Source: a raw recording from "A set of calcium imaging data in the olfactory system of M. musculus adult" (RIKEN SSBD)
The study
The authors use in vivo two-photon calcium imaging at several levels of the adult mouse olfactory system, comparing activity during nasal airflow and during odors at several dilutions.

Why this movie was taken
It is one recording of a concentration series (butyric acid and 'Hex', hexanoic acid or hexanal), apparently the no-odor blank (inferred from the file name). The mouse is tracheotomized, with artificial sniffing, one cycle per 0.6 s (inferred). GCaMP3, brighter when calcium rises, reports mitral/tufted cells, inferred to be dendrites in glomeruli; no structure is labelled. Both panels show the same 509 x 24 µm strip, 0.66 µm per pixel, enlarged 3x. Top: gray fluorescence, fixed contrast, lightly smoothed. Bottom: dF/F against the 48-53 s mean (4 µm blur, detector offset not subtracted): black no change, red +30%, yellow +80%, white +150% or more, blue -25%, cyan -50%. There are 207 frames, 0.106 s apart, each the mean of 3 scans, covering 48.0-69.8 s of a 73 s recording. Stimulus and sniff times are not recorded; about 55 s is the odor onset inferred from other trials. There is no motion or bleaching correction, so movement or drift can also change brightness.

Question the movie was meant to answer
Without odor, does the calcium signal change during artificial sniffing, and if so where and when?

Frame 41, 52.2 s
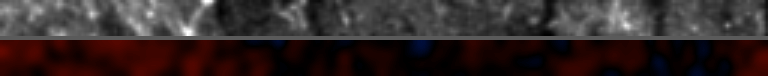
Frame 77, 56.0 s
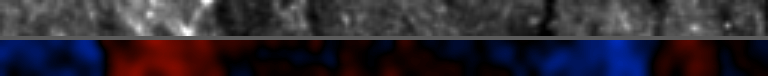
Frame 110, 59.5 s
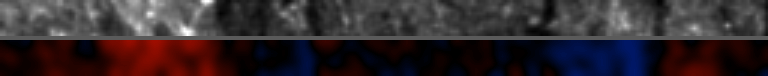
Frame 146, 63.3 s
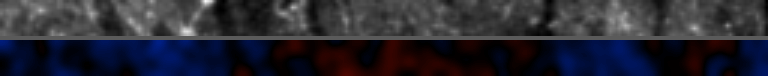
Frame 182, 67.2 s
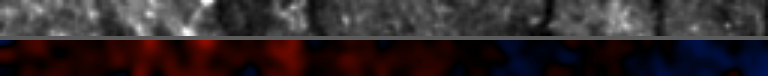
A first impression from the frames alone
Sustained suppression in one glomerulus ends within about one sniff and overshoots, while the excited glomerulus fades gradually. Seen: the third patch is below its mean from about 56 s to 61.0 s, then above it by 61.7 s and clearly higher at 62.3 s. The bright processes are still raised at that time and shrink smoothly through the transition. Inference: if their activity directly imposed the suppression, release should follow their gradual decline; a near-step release fits an external stimulus or flow ending better. Reduced sensory drive that returns, perhaps to terminals recovered from depression or presynaptic inhibition, would give an overshoot. Post-inhibitory rebound is an alternative.

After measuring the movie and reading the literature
Suppressed glomerulus switches back on within one sniff
In one nominally odor-free trial, one patch of smell-processing dendrites was dimmed for about 5.5 s, then recovered within about one artificial sniff and briefly overshot while an excited patch faded more slowly; what ended the dimming was not tested.

First the limits. This is one event in one patch, in one nominally blank trial of one mouse. No valve trace, second blank, input imaging or drug test exists here, and the test meant to separate an outside trigger from the neighbor's activity came out undecided.

What is seen: the strip holds several sharply bordered patches, very probably glomeruli, each brightening once per artificial sniff at about 1.67 Hz. At about 55.6 s one patch (B) brightens and another (F) darkens. F stays at -0.23 ± 0.03, then recovers within about one sniff: -0.30 at 60.92 s, -0.01 at 61.13 s, +0.33 at 61.77 s. The two-cycle step of +0.31 is three times the largest quiet-time excursion, and none of six other patches shows it. The overshoot has cycles of 0.146, 0.146 and 0.068, but only about +0.09 over the high early baseline. B had already lost about half its response and faded out near 63 s, although it also makes a small down-step at F's release, as does patch A.

Could processing have made this? Three-scan averaging and one-cycle smoothing limit timing but cannot create a step in one patch. The step survives in raw display values and in the dF/F panel, without matching shift or texture change.

What is inferred: release is probably set by the end of an external delivery (about 65%). In the four odor trials, most well-fitted excited offsets begin at 61.0-61.7 s, and patch A, suppressed in 2 of 4, begins recovering at 60.9-61.05 s with wide uncertainty. F's own suppression recurs in 0 of 4. A proportional copy of B explains F poorly (R2 0.64), so the reader was right that release does not follow B's decline gradually. But a threshold on B fits as well as a free box in time (0.80 versus 0.81), predicting release at 61.14 s. That prediction is fragile: a 0.1 s change in the onset reference moves it between 60.3 and 61.9 s. Threshold inhibition by B, or inhibition from unseen glomeruli, therefore stays open.

The mechanism is untested. F's sniff-locked amplitude fell from 0.143 to 0.082, then reached 0.179, compatible with withdrawn and restored input, as glutamate imaging would suggest (PMC8059884). Relative to the mean the fall is small and depends on the detector offset. Rebound is not excluded: patch A overshoots late after Hex.

F is excited by odors, resembling glomeruli suppressed at low and excited at high concentration (PMC11908152). Whether the blank carried trace odor or a flow change is unknown, and the likely source paper could not be read. What remains new is small: a timing difference between two patches in one event.

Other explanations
1. B, or a pool tracking it, suppresses F above a threshold: about 20%. For: R2 0.80; B is at 0.176 at F's on-half time and 0.146 when release starts. Against: the agreement depends on a freely chosen level: moving the onset reference by 0.1 s moves predicted release from 60.3 to 61.9 s; it does not itself explain the overshoot or the match to odor-trial offsets.
2. B drives F proportionally: about 5%. Same onset, but R2 0.64, and F is deepest at 58.5 s, after B's peak.
3. Lateral inhibition from unseen glomeruli ending with the stimulus: about 30% as the cellular route, compatible with the external trigger. No direct evidence for or against.
4. Post-inhibitory rebound as cause of the overshoot: about 35%. For: bump of about three cycles; patch A under Hex also goes above its baseline maximum later (0.112 and 0.096 at 63.8-66 s versus 0.078 and 0.044). Against: A was suppressed more deeply yet was only 0.046 and -0.024 at 62-63.8 s.
5. Baseline wandering contributes to the overshoot: about 20%. F starts high at 48-51 s. Against: two overshoot cycles are 0.146 versus 0.050 at most before, immediately after release.
6. Focus, movement or lamp artefact: under 3%.
7. What the blank delivers (trace odor, solvent, flow change): cannot tell. B responds to Hex, but A is suppressed by Hex and not in the blank.

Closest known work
Nearest: PMC8059884 (opened at passages): glutamate and M/T calcium in glomeruli; 7.2% of glomerulus-odor pairs purely suppressed; suppressive M/T calcium responses nearly always accompanied by suppressed glutamate. Same: sustained glomerular suppression beside excited neighbors. Differs, and all that is left as new: a nominal blank, and release within about one sniff with overshoot while a neighbor is still fading, in one event.
PMC11908152 (opened at passages): M/T glomeruli suppressed at low and excited at high concentration (DI type, 92 glomeruli, 10%). Same: F is suppressed in the blank and excited by odor. Differs: concentration curves, not offset timing.
PMC3578271 (abstract opening only): juxtaglomerular neurons code odor onset and offset; other cell type.
PMC13116878 (abstract opening only): basal glomerular activity partly from airflow-evoked sensory neuron spiking.
PMC7335155 (abstract opening only): antagonism in sensory neurons, a possible cause of reduced drive.
PMC4585128 (abstract opening only): peripheral adaptation lowers glomerular responses; relevant to B's fading.

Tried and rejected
Rejected: focus or drift step; global brightness step; gamma or display scaling; release as a proportional filtered copy of B, A, C, D or G (best R2 0.64). Not rejected: threshold on B (R2 0.80). A threshold on C also reached 0.80 with a 1 s filter, but unfiltered C falls below its onset level by about 57.3 s. The fit for B gave poorly bounded parameters and was not used. My earlier argument that A shows no overshoot was withdrawn: it overshoots late. A search for mitral offset rebound gave no matching title or abstract opening.

